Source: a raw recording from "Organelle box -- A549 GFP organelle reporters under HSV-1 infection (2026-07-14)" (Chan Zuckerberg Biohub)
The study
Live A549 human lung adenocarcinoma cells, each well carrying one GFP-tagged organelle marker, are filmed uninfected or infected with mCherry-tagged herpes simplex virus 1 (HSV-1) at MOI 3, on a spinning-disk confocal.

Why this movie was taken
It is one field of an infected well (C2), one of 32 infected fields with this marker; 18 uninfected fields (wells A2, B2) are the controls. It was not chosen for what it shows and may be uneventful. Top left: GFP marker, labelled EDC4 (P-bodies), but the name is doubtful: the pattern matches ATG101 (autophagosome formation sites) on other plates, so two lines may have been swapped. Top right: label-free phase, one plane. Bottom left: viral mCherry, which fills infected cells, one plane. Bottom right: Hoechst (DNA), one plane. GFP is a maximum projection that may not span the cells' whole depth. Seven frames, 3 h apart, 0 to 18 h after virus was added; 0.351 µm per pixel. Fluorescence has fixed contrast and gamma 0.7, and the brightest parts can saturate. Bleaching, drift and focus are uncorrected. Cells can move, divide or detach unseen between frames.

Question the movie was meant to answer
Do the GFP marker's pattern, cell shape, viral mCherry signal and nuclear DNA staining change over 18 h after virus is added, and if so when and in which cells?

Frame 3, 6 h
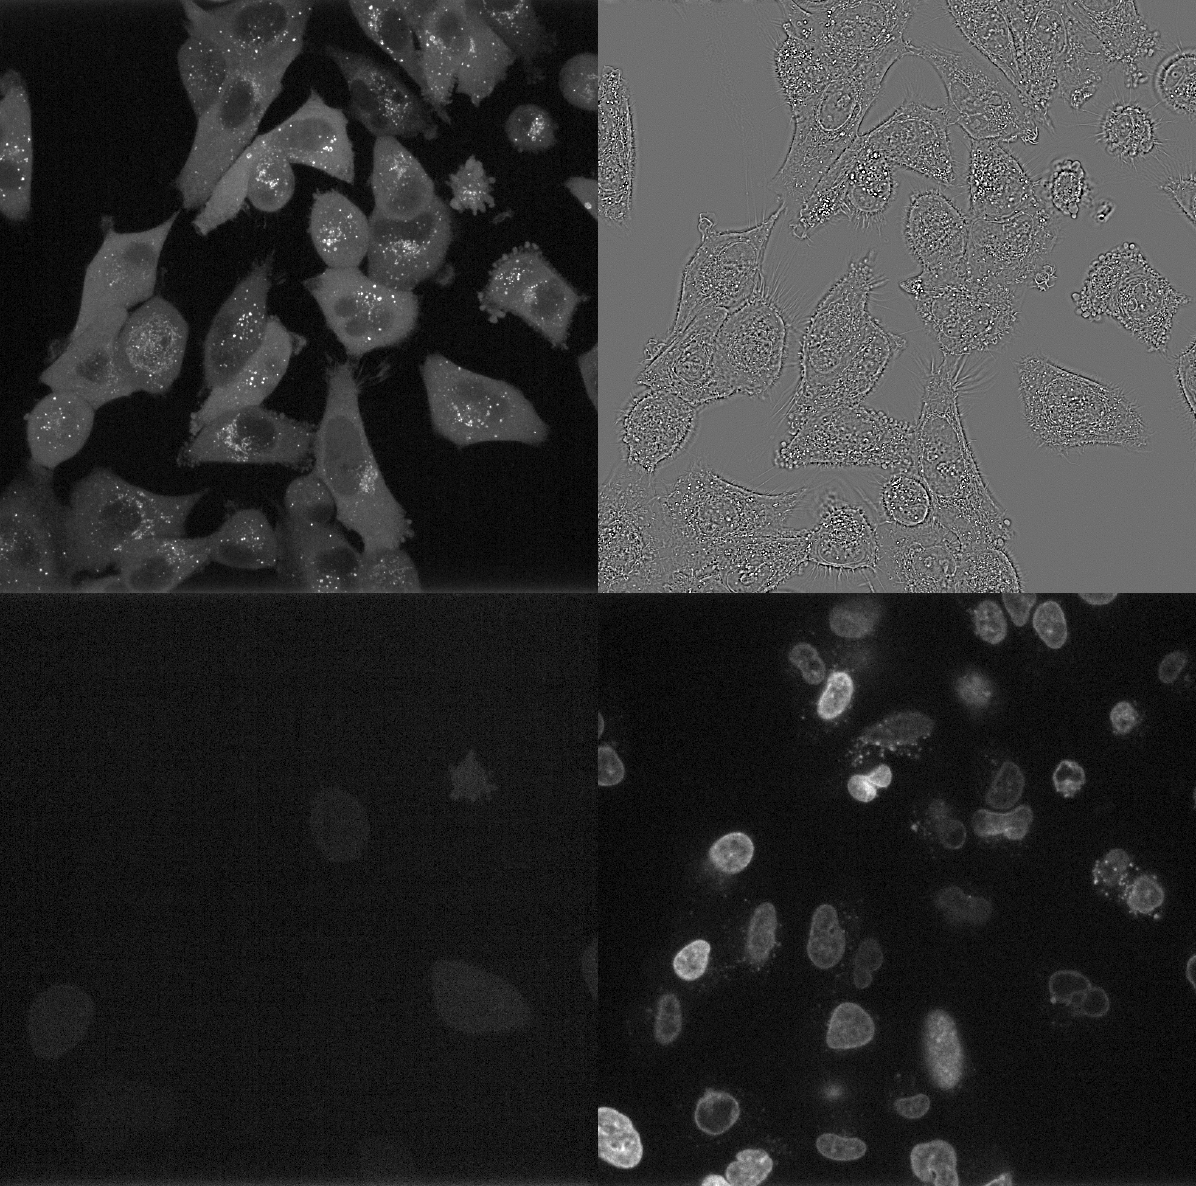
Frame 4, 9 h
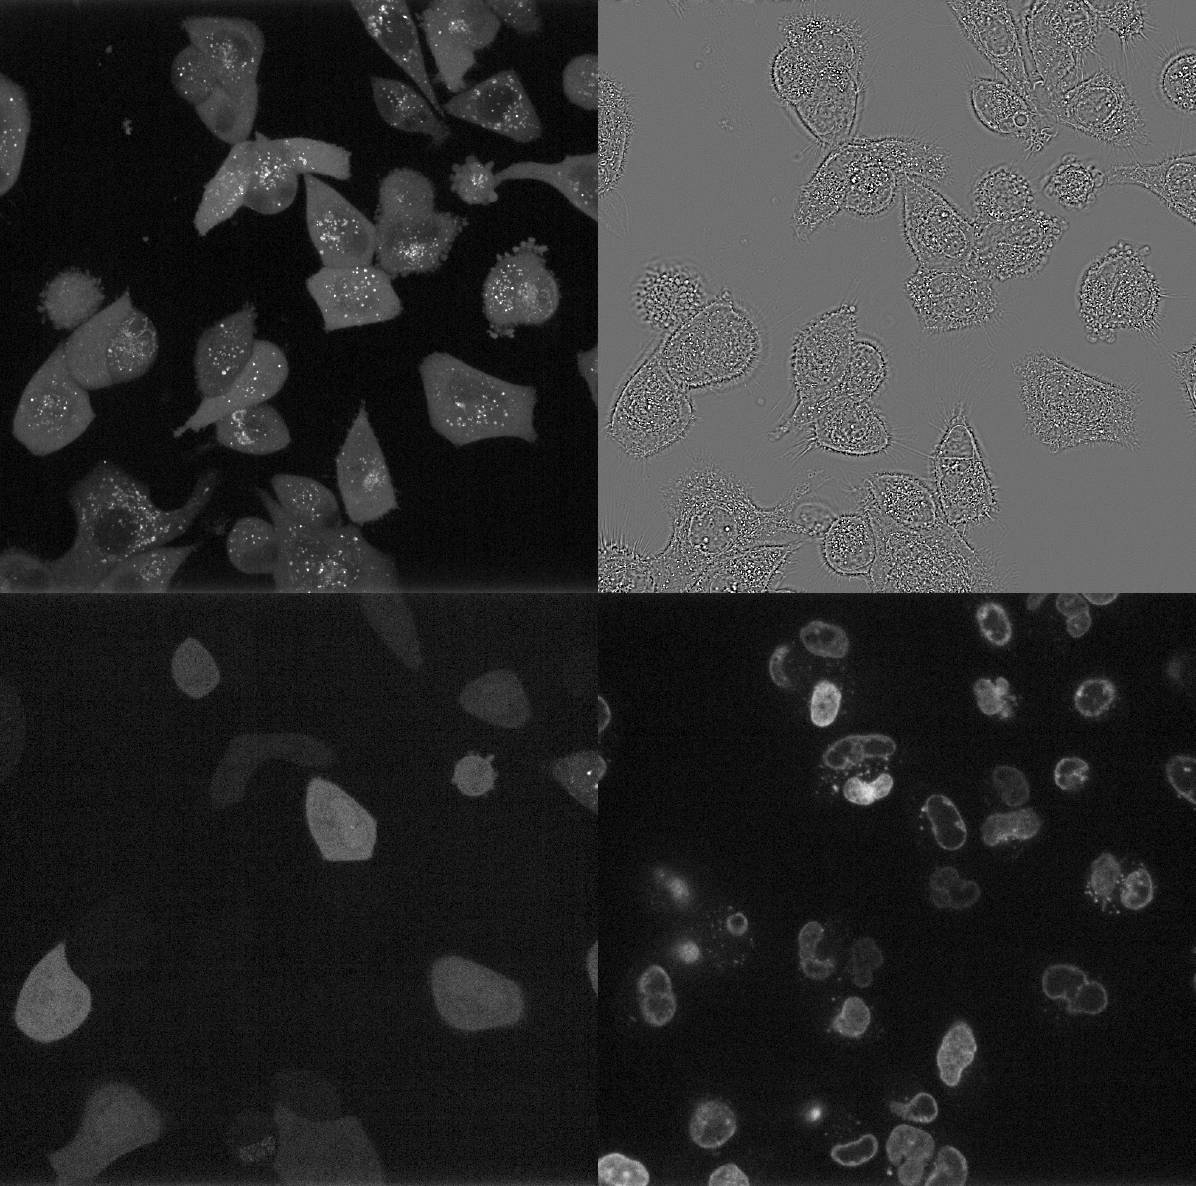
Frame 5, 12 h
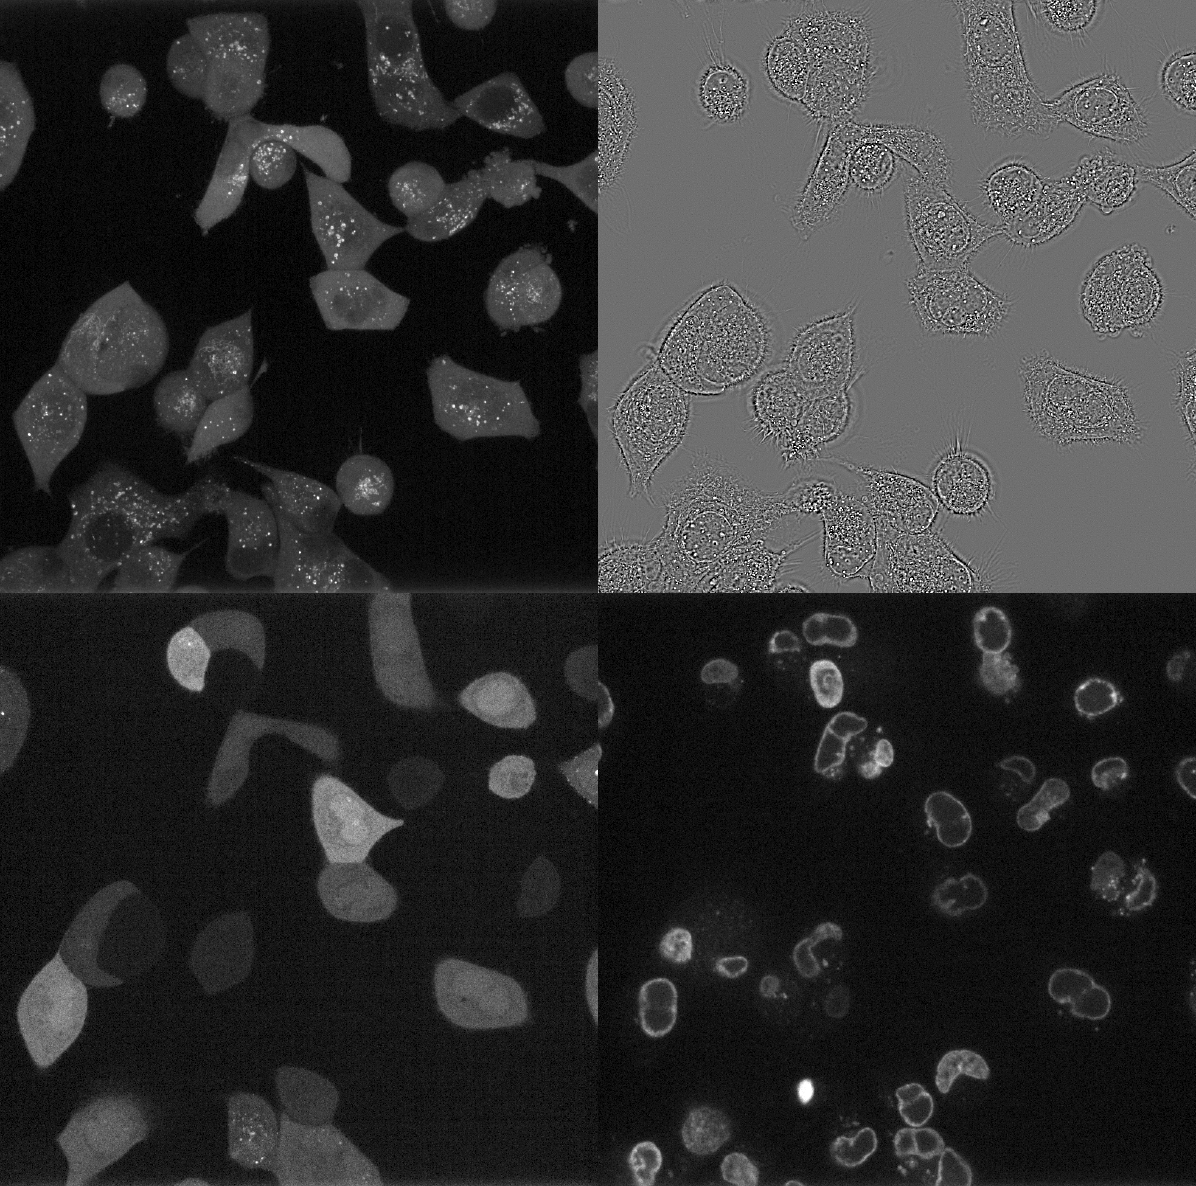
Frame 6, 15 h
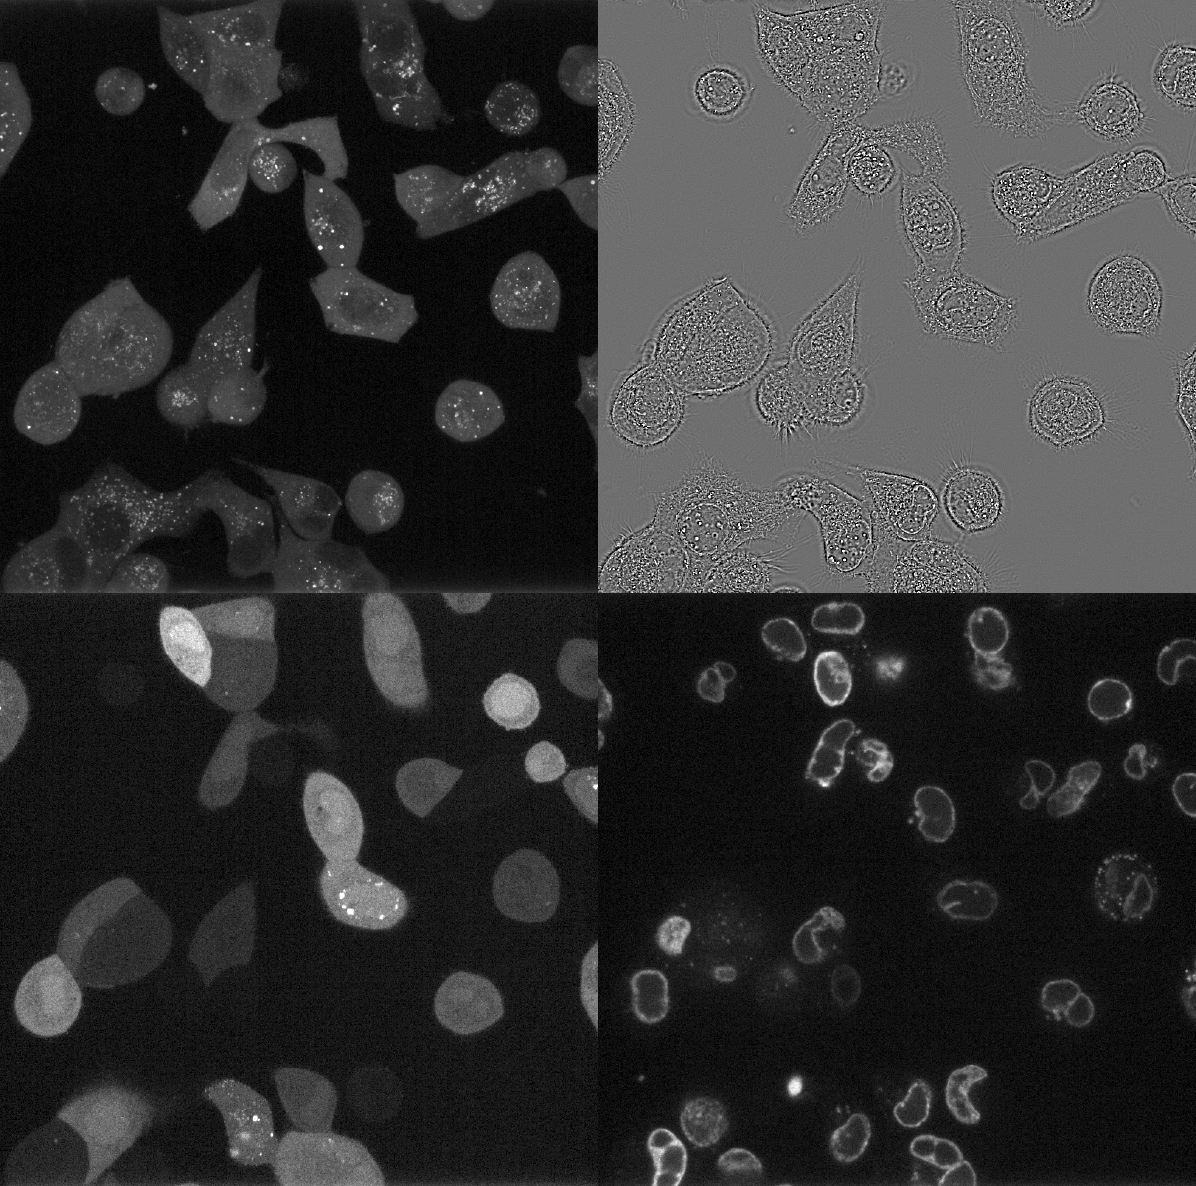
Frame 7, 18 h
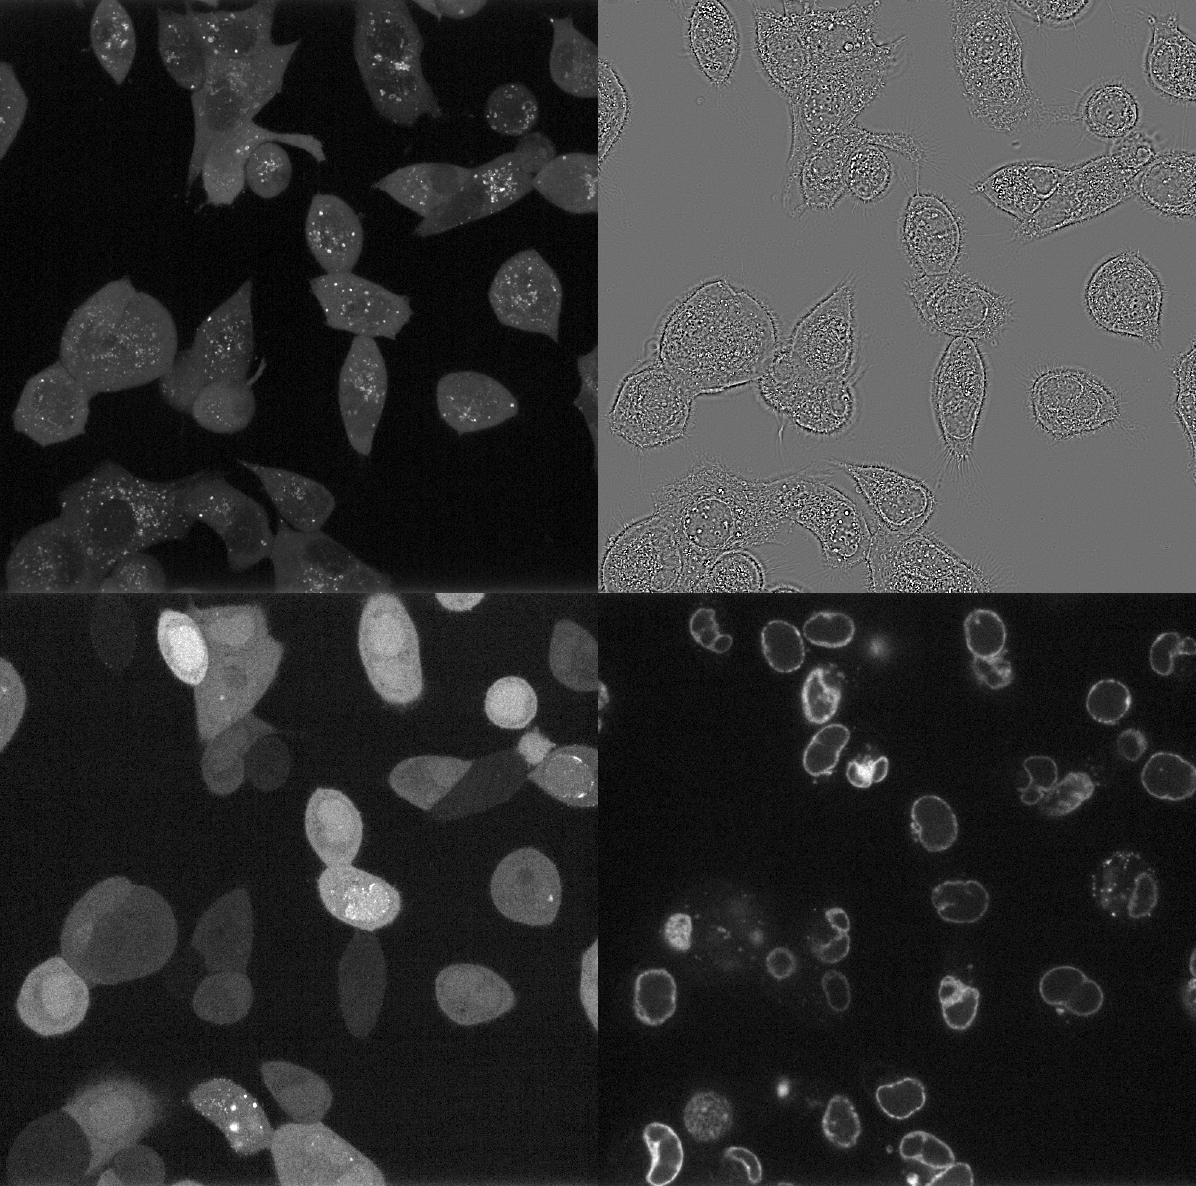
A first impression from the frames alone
Viral mCherry forms bright bodies at the nuclear rim, then accumulates inside the nucleus. Seen: the neighbour has smooth mCherry at 12 h and bright bodies along the nuclear rim at 15 h. By 18 h it has finer patches inside the nuclear outline, and nuclear mCherry has gone from equal to the cytoplasm's to about 1.5 times higher. The curved lower cell keeps discrete bodies through 18 h. The bodies have no obvious GFP counterparts. Known: HSV-1 assembles capsids in the nucleus and remodels the nuclear envelope, and mCherry resists degradation in lysosomes. Inference: the reporter may be recruited to assembly sites or aggregates, or held in perinuclear lysosomes at first and then enter through an altered nuclear envelope. The background expects mCherry simply to fill the cell.

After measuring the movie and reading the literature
Viral red bodies form inside some herpes-infected nuclei
In about a third of the herpes-infected cell nuclei scored (10 of 27) the virus's red tag does not just fill the cell but also forms bright bodies, resembling the clumps already known when a herpes shell protein carries a fluorescent tag; in one cell, bodies at the nuclear edge were followed by fine patches inside.

The fusion partner of this reporter is not stated, and no z-stack or marker is available, so what the bodies are remains inference.

The first reader's description holds for the focal cell. It is smooth at 12 h, has bodies around its nucleus at 15 h and fine patches inside the nucleus at 18 h. At 15 h, 8 of 9 bodies sit within about 1 µm of the DNA rim, a band covering 22% of the cell; at 18 h, 2 of 12 do. The bodies' share of signal stays near 14%. The curved cell keeps and enlarges its bodies. The nuclear excess is about 1.2 at 12 h, 1.3 at 15 h and 1.4 at 18 h, more gradual than reported.

Bodies are regular but not universal: 10 of 27 clearly ringed infected nuclei have them at the last frame, across all four infected fields, against 0 of 226 uninfected nucleus-frames. Each of the ten has at least one inside the ring. The rim preference is not general: 16 of 36 bodies are in the rim band where 17.0 are expected. It describes the focal cell at 15 h, not the infection.

This best fits aggregates of a tagged viral structural protein. Tagged VP26, the small capsid protein, is known to pass through grainy and aggregated nuclear stages (PMC3432071), and two cells here look grainy before large bodies, by eye. In live cells VP26-mCherry capsids did not collect at the envelope (PMC8673650). Against it, 17 of 27 nuclei have no body, many of the brightest cells are smooth, and contrast falls with brightness. A mixed stock or cleavage could reconcile these; neither is tested.

Entry through an altered envelope is not supported: the reporter was nuclear before bodies appeared and the curved cell shows the same rise with bodies kept. GFP in the focal nucleus rises slightly at 18 h, but more so in the smooth oval cell, and GFP is a projection. Lysosomes are unlikely for bodies inside the ring, but not excluded for the focal rim bodies at 15 h.

Could the imaging have produced it? The mCherry is one plane, not a projection, so averaging did not create bodies. Plane choice could have created the rim-to-interior change: the Hoechst rim is equally sharp, but only 1 of 8 matched pairs lost all rim bodies. Clipping and a brightness-dependent cut-off exaggerate the shrinkage. What is left as possibly new is breakup in one cell, at about 15%.

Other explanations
1. Plane or nuclear rotation change explains the 15-to-18 h change (about 50%, for that step only). For: one plane, 3 h gap, full rim loss in 1 of 8 pairs. Against: Hoechst outline, infolding and sharpness are similar. It cannot explain the bodies themselves.
2. Perinuclear lysosomes. For: mCherry resists degradation (established knowledge); cytoplasmic dots exist; at 15 h the focal bodies sit 0-3 px outside to 0 px of the rim peak, so inner, outer or overlying position is unresolved in that cell. Against: bodies inside the ring in 10 of 10 positive nuclei, though one plane has some depth. About 10% for nuclear bodies; open for cytoplasmic dots and for the focal cell at 15 h.
3. Entry through an altered nuclear envelope (about 5%). For: GFP N/C rises 0.74 to 0.86 in the focal nucleus at 18 h. Against: mCherry was already nuclear at 12 h; the curved cell shows the same N/C rise with bodies kept; GFP rises more in the smooth oval cell, 0.81 to 1.07. GFP is a projection, so this is weak evidence either way.
4. Mixed stock or cleavage of a fusion (about 30%, compatible with the best explanation). For: smooth and punctate neighbours. Not testable here.
5. Aggregated free mCherry or a non-structural fusion (about 20%). For: smooth fill in most cells. Against: bodies in dim cells, none in many bright ones.
6. Autofluorescence or bleed-through (under 2%): 0 spots in 14 uninfected frames, 0 of 226 nucleus-frames, no GFP match.

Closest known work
PMC3432071 (opened), nearest: tagged VP26 in HSV-1 forms large nuclear aggregates; nuclei scored none, single, grainy or aggregate; likened to assemblons, prominent at 16 h; depends on tag, cell type and stage. Same: nuclear bodies in a subset of cells, grainy class. Differs: fixed cells for the time course, Vero/HeLa/RPE, fusion known; passages read do not describe one cell's aggregates breaking up. Left as new: A549 time-lapse of the same kind of body, and one possible breakup.
PMC8673650 (opened): VP26-mCherry and Hoechst in live Vero cells, 4-12 h; no capsid build-up at the nuclear envelope. Same: tag colour, chromatin ring. Differs: single-capsid tracking.
PMC5977239 (opened): HSV-2 VP26-mNeonGreen with nuclear, cytoplasmic-dot and cell-edge fluorescence without aggregates; says earlier tagged viruses aggregated and some reverted to non-fluorescent virus.
PMC2913958 (abstract only): VP26 mutant with capsid aggregates in the nucleus.

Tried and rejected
A check's per-nucleus N/C values rejected (ring left the cell); repeated with rings confined to cell pixels. A check spot totals include noise peaks in infected frames; used only for presence versus absence. A check rows with merged or lost nuclei not used. A check's counts and pair list are void (an empty rim bin gave NaN); fixed in a check, only its binomial value is kept.
Rim enrichment across fields: tested, not found.
Repeat of rim loss: 8 matched pairs. Rim area 145 to 0 px in the focal cell; falling but not lost in the curved cell at 15-18 h (104 to 57, interior 66 to 89), field_C_2_14 (128 to 74, ring lost), field_D_2_7 (31 to 24) and field_D_2_12 (32 to 21); rising or level in the other 3. By eye, a field_C_2_14 nucleus saturates and a field_D_2_7 cell rounds up; neither counts.
Core variability of mCherry did not separate 15 from 18 h (CV 0.19, 0.21). A last search on assemblons was refused.

